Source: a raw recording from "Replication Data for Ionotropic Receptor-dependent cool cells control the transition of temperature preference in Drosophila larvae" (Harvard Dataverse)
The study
The authors ask how temperature-sensing neurons contribute to temperature preference in Drosophila larvae of different ages. They combine behaviour on thermal gradients, optogenetics, immunostaining and calcium imaging.

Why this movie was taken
It is one of 21 recordings collected to compare the calcium signals of dorsal organ cool cells (DOCCs; three sensory neurons per side, each with a dendrite bulb) at 72 and 120 h after egg laying. This is the head of a live 72 h (early third-instar) larva, Ir21a-Gal4;UAS-GCaMP6m, held in PBS between slide and coverslip. Grey is GCaMP6m fluorescence (brighter = more calcium) plus background, probably cuticle or tissue autofluorescence. Not all DOCCs need be in view. Single panel, 0.298 µm/pixel; 88 frames, 2.41 s apart, 0 to 209.6 s. Each frame is a maximum projection of a z-stack, lightly blurred, at one fixed contrast (gamma 0.7), so depth is lost. Nominal protocol: about 26 °C for 0-30 s, then cooling towards 14 °C at 30-60, 90-120 and 150-180 s (about frames 14-27, 39-51, 64-76), each followed by 30 s of rewarming. The actual temperature trace is unknown and may be offset by several seconds. There is no motion correction: movement and focus shifts can also change brightness.

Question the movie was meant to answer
Does fluorescence in the labelled neurons change over the temperature cycles, and if so where, when and how repeatably?

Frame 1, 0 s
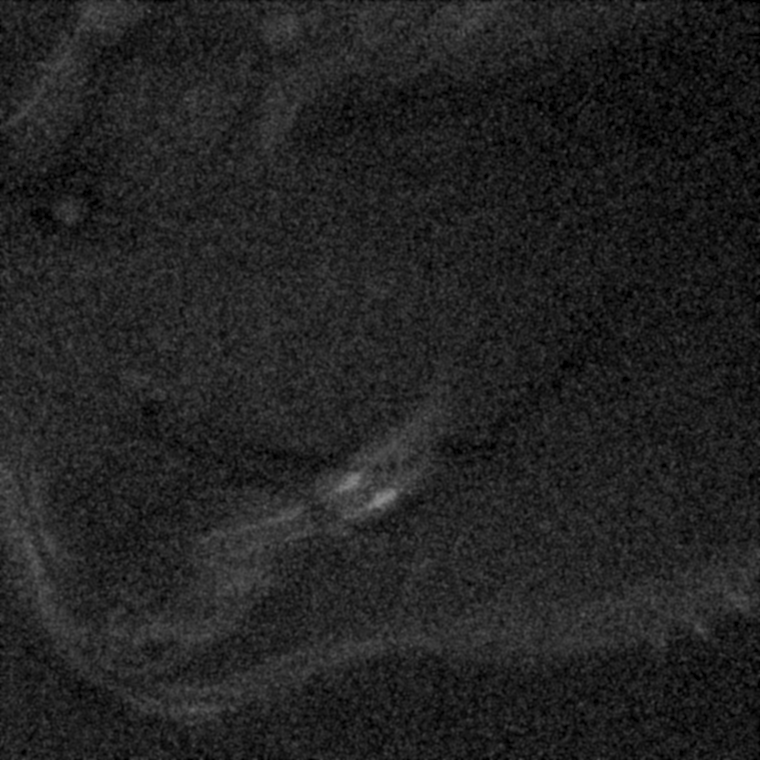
The cells being filmed are probably dorsal organ cool cells, thermosensory neurons in a ganglion near the larval head tip. Each sends a dendrite forward, ending in a bulb, and an axon back to the brain. In other work, cool sensing in these cells requires the ionotropic receptors Ir21a, Ir25a and Ir93a. Cooling depolarises the neurons and raises their calcium, most strongly while temperature is falling, and warming suppresses them. Ir21a-Gal4 drives GCaMP6m here, so fluorescence reports calcium inside these cells. Three cooling and rewarming cycles will test whether their calcium follows temperature, and whether it does so reproducibly.

At nominally steady 26 °C, the neurons appear to be near rest, with modest calcium. Two small, elongated signals lie side by side, only moderately above background, and are probably the cell bodies of two neurons; a third could be dim, overlapping or out of view. Faint strands run from them toward the rounded head tip, where dendrites would be expected, and a dimmer band leads the other way, possibly axons or associated tissue. Dendrite bulbs cannot be identified securely. The head outline is probably cuticle autofluorescence. One frame cannot separate resting calcium from differences in expression or focus, so this is the baseline for comparison.

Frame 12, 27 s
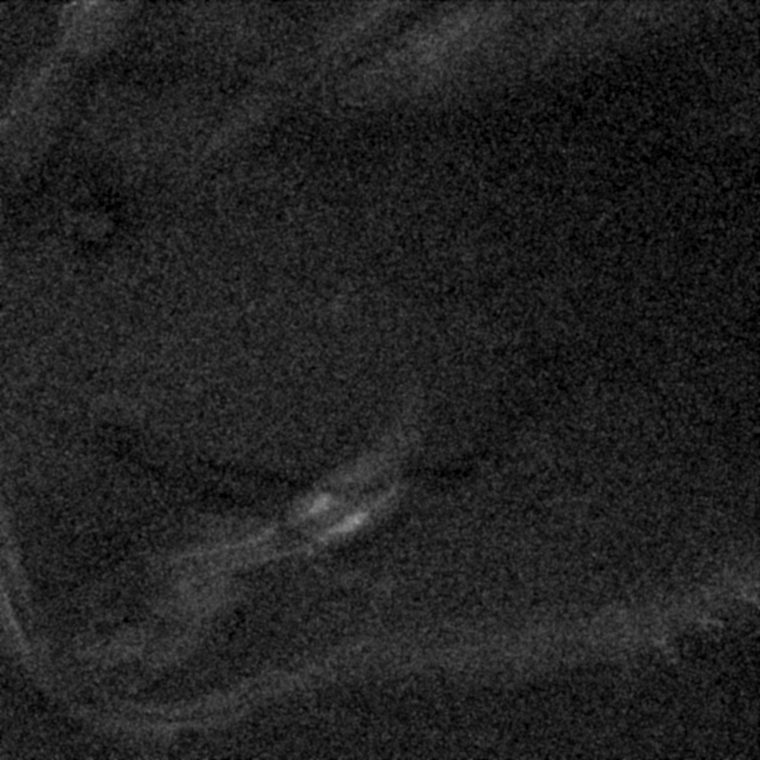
The cool cells stay near resting calcium through the nominally steady 26 °C period. GCaMP fluorescence in the two probable cell bodies changes only slightly, without a sustained rise, and the small variations are no larger than the shape and focus changes that accompany movement. Neither cell shows a clear spontaneous transient. This fits neurons held in balance at constant temperature, probably with a low tonic calcium level, though slow imaging could miss brief activity.

The larva is alive and incompletely restrained: its ganglion and head cuticle shift together, first one way and then back toward the head tip, probably through muscle contraction or slow settling. The strands extending forward from the two cells look sharper by the end, supporting the idea that they are paired dendrites. Since the cell bodies do not brighten clearly with them, a change in focus or tilt is likelier than dendritic calcium entry. Their bulbs remain unidentified. The baseline before the first nominal cooling is therefore fairly stable, but movement limits how small a response could be trusted.

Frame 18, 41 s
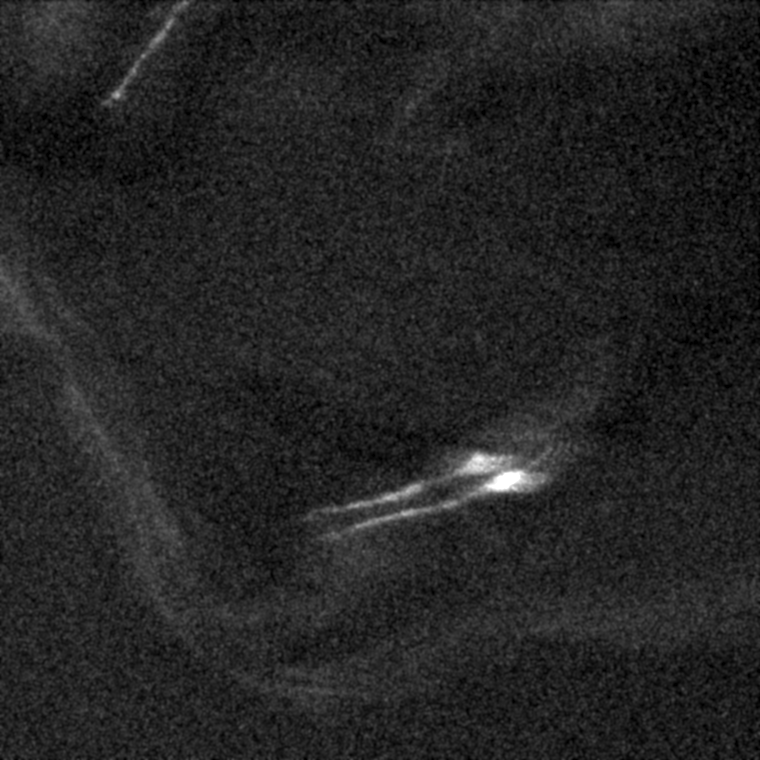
Both cool cells switch from rest to strong activity as the first nominal cooling begins. Their GCaMP signal starts to climb at 29 s, passes half its height at about 30 s in the cell bodies and about a second later in the forward dendrites, and is near its peak by 34 s. It stays high to 41 s, although the brighter cell then reaches the top of the display range, so any further rise in it could not be seen. Cooling probably opens Ir-dependent conductances in the dendritic endings, and the depolarisation spreads back and draws calcium in through voltage-gated channels. Soma and dendrite rise too closely together for this frame rate to show which leads.

Sharper focus may add to the first step, and the larva pulls its head back nearly 20 µm between 31 and 34 s and about 15 µm again by 41 s, when the cell bodies blur. Yet the cuticle does not brighten in parallel, so a real calcium rise is the better explanation. A thin process also appears across the head from 31 s, probably a dendrite of a cool cell on the other side; its small bright end could be a bulb. The paired strands now look securely like dendrites, and an axon curves back from at least one cell. Rewarming must show whether this calcium follows temperature.

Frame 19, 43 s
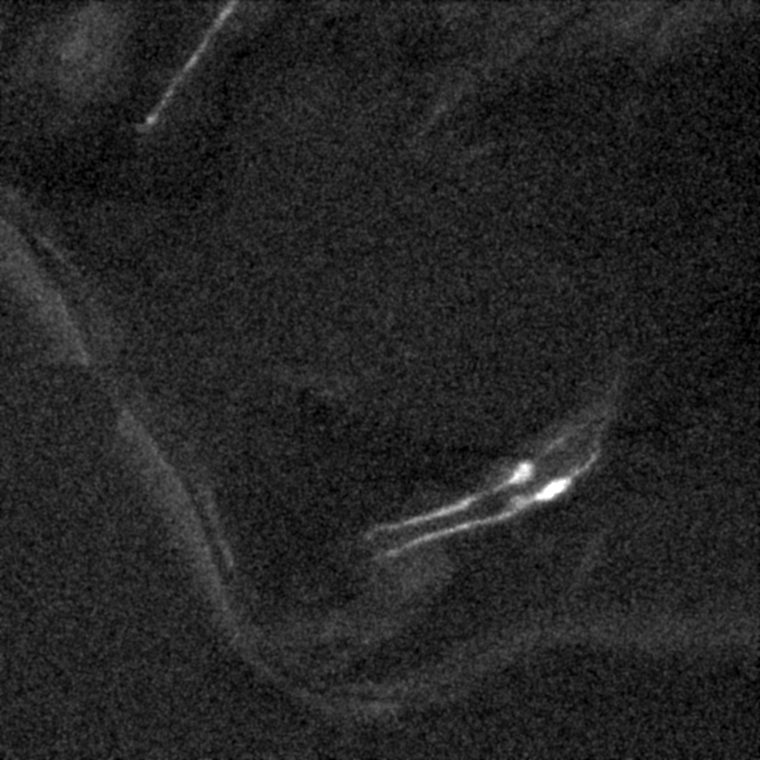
The cool cells keep their calcium high about 13 s into the nominal cooling, with no sign yet of recovery. Both cell bodies and their forward dendrites remain bright, and the process from the probable opposite-side cell stays bright too. This fits continued drive from a still-falling temperature, although GCaMP6m's slow decay would also hold the signal up. The cell bodies look more compact because the head has settled into sharper focus, so this is not evidence of a further calcium rise.

The larva pulls its head back: cuticle, ganglion and opposite-side process all shift together away from the head tip, probably by muscle contraction. The steadier view shows axons leaving both cells and converging rearward, probably into the antennal nerve, which would carry the cooling signal to the brain. A dim swelling just ahead of the brighter cell body could be the third cool cell, less active or out of focus, or simply part of the same neuron.

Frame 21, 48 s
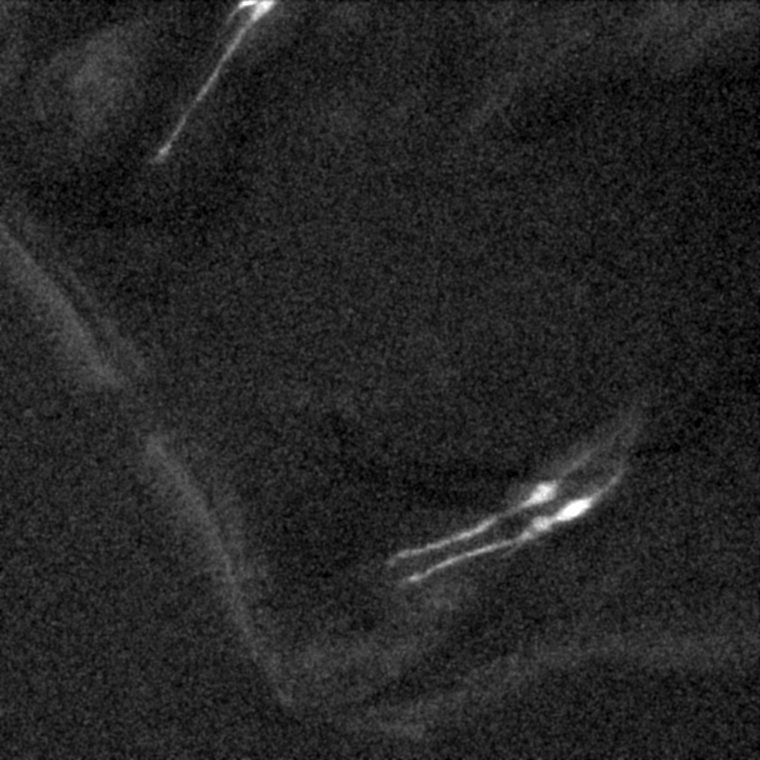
The two main cool cells are still in their high-calcium state about 18 s into the nominal cooling. Their cell bodies and dendrites stay bright, and the dimmer cell holds nearly level, so cold-driven calcium entry is probably close to balance with removal, with GCaMP6m's slow decay helping to hold the signal up. The brighter cell sits at the top of the display range, so a further rise in it would be hidden.

The swelling just ahead of the brighter cell body grows rounder and brighter by more than a third since 43 s, and a faint second strand seems to leave it alongside the main dendrite. This is probably a third cool cell joining late. In other work each ganglion has two A-type cells that respond together and one B-type cell, the most anterior, which responds more slowly (PMC11459462); in other 72 h larvae recorded in the same way, a third, most anterior cell body lights up several seconds after the first two. The head is still moving here, so coming into focus may also contribute.

That movement also brings bright, cell-body-like signal into view at the base of the opposite-side process, which supports calling the process a dendrite. The cool cells of both sides therefore appear active together, but the opposite cell body was out of view earlier, so its onset cannot be timed.

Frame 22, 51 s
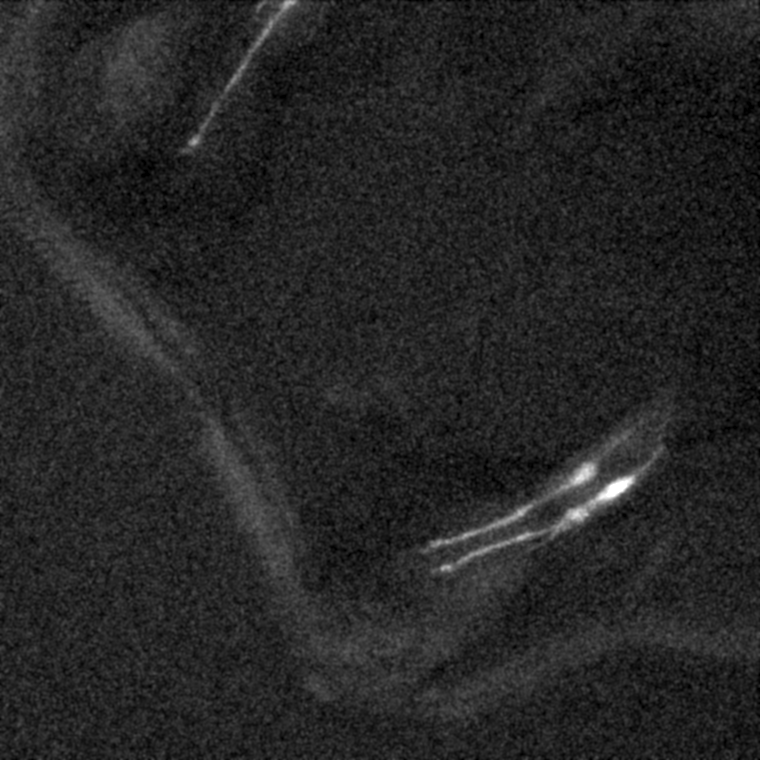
The cool cells hold their high-calcium state about 21 s into the nominal cooling. The brighter cell body, both forward dendrites and the opposite-side dendrite all stay strongly lit. The neighbouring cell body looks slightly dimmer, but the change is too small to separate from refocusing, so recovery has not clearly begun. Drive from continued cooling, plus GCaMP6m's slow decay, still explains this.

The larva pulls its head back again, probably by muscle contraction, carrying the cuticle and both sets of neurons together. The cell bodies travel slightly farther than the dendrite tips, so the dendrites look a little longer, through mild stretch or a flatter tilt. The opposite cell body mostly slips out of view, which says nothing about its calcium.

The swelling ahead of the brighter cell stays distinct through this movement and keeps its faint strand, strengthening the case for a third cool cell. Small beads near the dendrite tips on both sides may be bulbs or swellings just below them.

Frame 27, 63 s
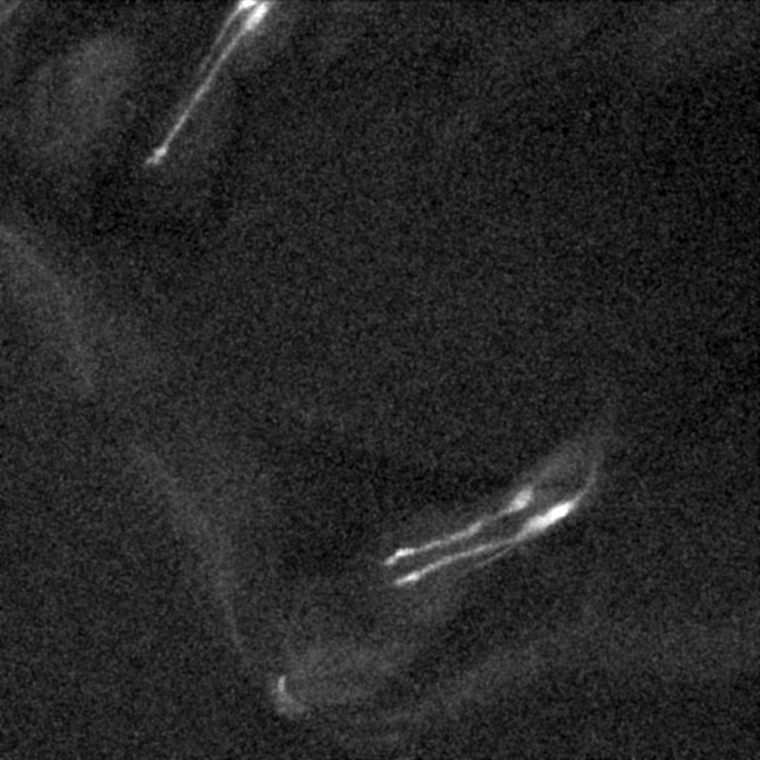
The cool cells remain in their high-calcium state through the end of the nominal cooling, with no clear off-response about 3 s after rewarming was due. Cell bodies and dendrites on both sides stay well above their resting signal. The two neighbouring cell bodies look slightly dimmer by 63 s while the dendrite ends look brighter, a split better explained by tilt and refocusing than by calcium moving between compartments. A lag in the real temperature and GCaMP6m's slow decay could both hide an early fall.

The larva briefly pulls back, then its head slides forward, fastest after 58 s, probably as muscles relax. This brings the beaded dendrite ends into sharper view, making them likelier to be the sensory bulbs. On the opposite side, two dendrites now run back to adjacent bright cell bodies, so at least two cool cells are active there, not just one. The probable third cell on the near side is distinct until 60 s, then overlaps its neighbour, although its separate strand persists.

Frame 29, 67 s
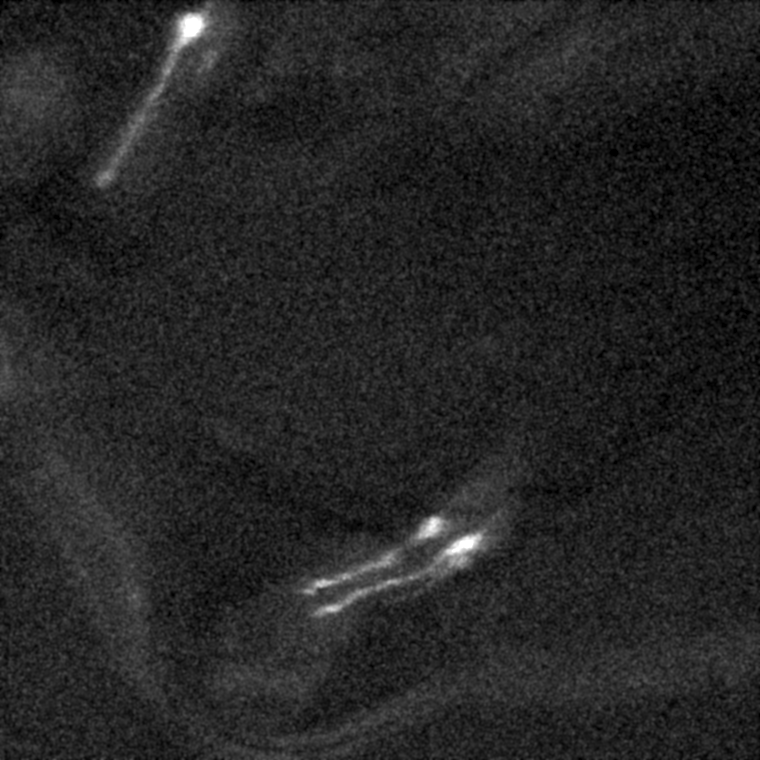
The cool cells still hold high calcium about 7 s after rewarming was due, and no convincing off-response has begun. On the near side both main cell bodies stay bright and look rounder, while their dendrites and the axons behind them soften. Weaker dendritic signal could be an early sign of reduced sensory drive, but the head-tip cuticle also loses its sharp edge, so a change of focus or tilt is likelier. A lag in the real temperature and slow GCaMP6m decay remain possible reasons for the persistence.

The larva's head keeps sliding forward, carrying both ganglia with it and bringing one intensely bright, round opposite-side cell body fully into view. That cell is clearly active, but its apparent brightening cannot be read as fresh calcium entry. Its neighbour dims at the same time, probably by leaving focus, though an earlier recovery in that cell is possible. On the near side, a dimmer lobe beside the brighter cell body at 67 s fits the probable third cell.

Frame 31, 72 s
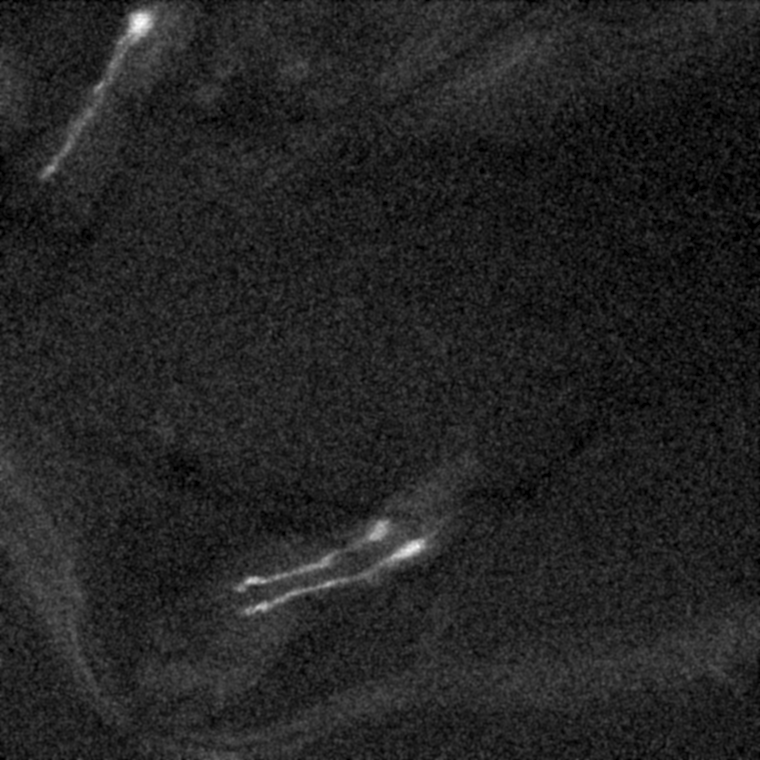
The cool cells begin to lose calcium, about 10-12 s after rewarming was due. Both near-side cell bodies and the bright opposite-side cell body dim from 67 to 72 s, mostly after 70 s; the near-side cell bodies lose roughly 40-50% of their signal, though all stay clearly visible. Simple defocus explains this poorly, because the dendrites and their beaded ends become sharper and the change occurs on both sides. Warming probably closes the cold-driven conductances, letting pumps and exchangers clear calcium, while GCaMP6m's slow decay stretches the fall over several seconds. The dendrites lose only about a tenth of their signal in the same interval, so recovery appears to show first in the cell bodies. Sharper dendrite focus could exaggerate that order, so it does not establish where calcium is cleared first.

The larva's head continues forward, more slowly after 70 s, carrying both sets of neurons. The dim lobe beside the brighter near-side cell body is lost by 70 s; a change of tilt or focus is likelier than such abrupt inactivation, so the third cell remains only probable.

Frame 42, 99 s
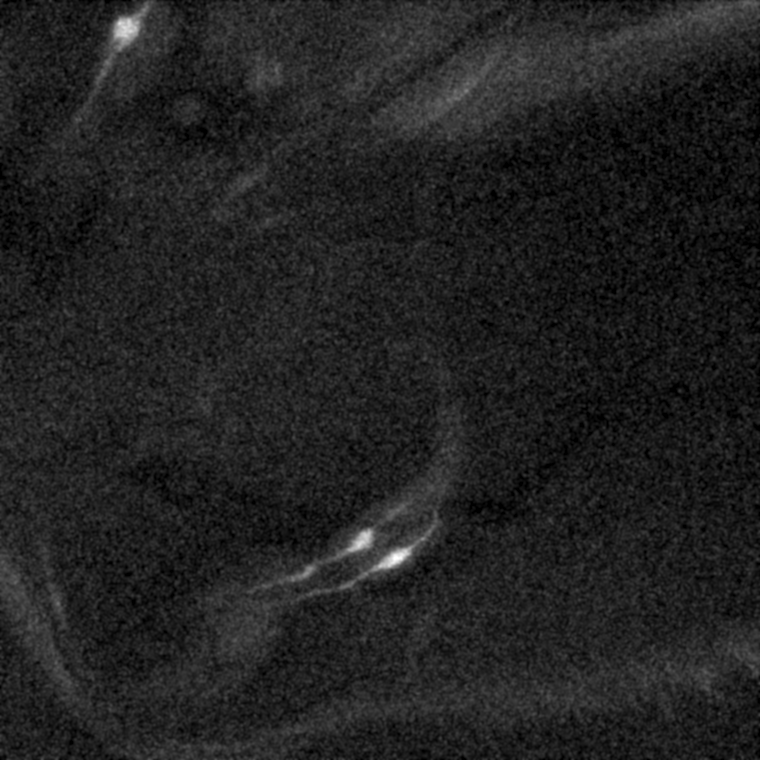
The cool cells complete their off-response and then switch on again, so their calcium follows the temperature cycle. The near-side cell bodies pass half of their fall at about 73 s and the dendrites about 4 s later. By 89-94 s the dendrites are nearly lost and the cell bodies stand out from the ganglion by about half as much as at the start or less, while the opposite-side cell fades with them. The ganglion outline and cuticle stay visible, so defocus alone cannot explain the loss. Warming probably closes the cold-driven conductances and removes tonic drive while pumps and exchangers clear calcium, taking it below the starting level, though some bleaching may add to the drop.

At 96 s, about 6 s after the second nominal cooling began, both near-side cell bodies and their axons brighten faintly; by 99 s they and the opposite-side cell are strongly lit. The other side's lag is at most about one frame and may reflect only when each depth was scanned. The on-step is much faster than the decay, as expected for rapid calcium entry and slow GCaMP6m recovery. The dendrite ends remain dim, through tilt, an unfinished rise or both, so they cannot show where the response starts. Only two near-side cell bodies clearly reactivate, with no separate third body yet visible ahead of them.

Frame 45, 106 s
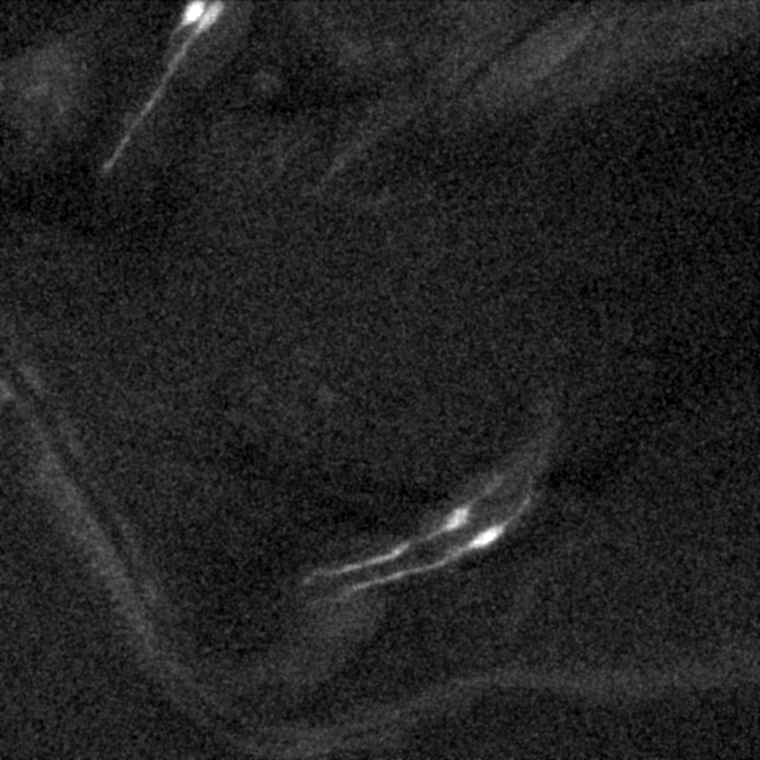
The cool cells finish building their second calcium response and then hold it about 16 s into the nominal cooling, much as they did in the first cycle. From 99 to 101 s both near-side dendrites light up further toward their ends, and the brighter cell body and its axon gain a little, while the ganglion hardly moves, so continued cold-driven calcium entry is the likely cause. After 101 s the cell bodies show no clear further rise, suggesting that entry and removal are near balance. The dimmer cell levels off about a fifth below its level early in the first response; adaptation, bleaching or a change of depth could each contribute.

The larva then pulls its head back sharply, by almost 30 µm between 101 and 106 s, probably by muscle contraction, carrying cuticle and both ganglia together. This brings a second opposite-side cell body into view beside the first, so at least two cells there are active again, though the second's onset cannot be timed. A small bead at one near-side dendrite tip by 106 s could be a sensory bulb; no clear third near-side cell has appeared yet.

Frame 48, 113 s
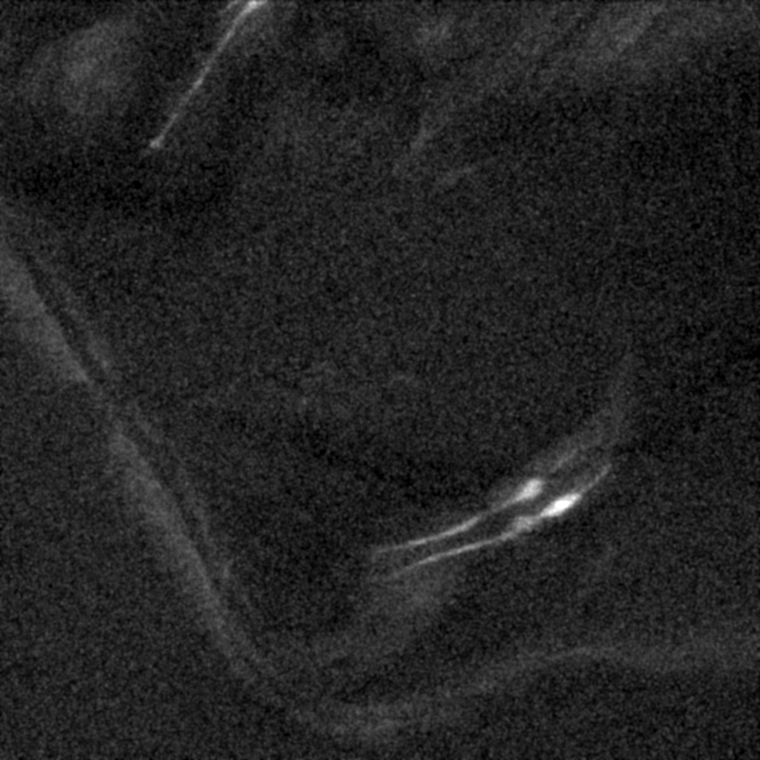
The cool cells sustain their second response about 23 s into the nominal cooling, as they did at this stage of the first. Both near-side cell bodies, their dendrites and one axon stay strongly lit. The dimmer cell body broadens and fades slightly by 113 s, but that is too small to separate from refocusing, so entry and removal of calcium still appear near balance.

From 108-111 s a lobe separates again just ahead of the brighter near-side cell body, about 12-14 s after these cells first brightened, close to its delay in the first cooling. That repeat strengthens the case for a third, later-responding cool cell. Its forward position and lateness fit the slower B-type cell described in other work (PMC11459462), and in another larva that moved much less, a most-anterior third cell also lit after its two neighbours. Here the head was drawn back both times, however, so the same tilt may help expose it and its exact onset remains uncertain.

Cuticle and both sets of neurons keep moving steadily rearward, carrying the opposite cell bodies out of view while their beaded dendrite end, probably a bulb, stays visible. Rearward movement in both coolings could be muscular or thermal drift of the preparation.

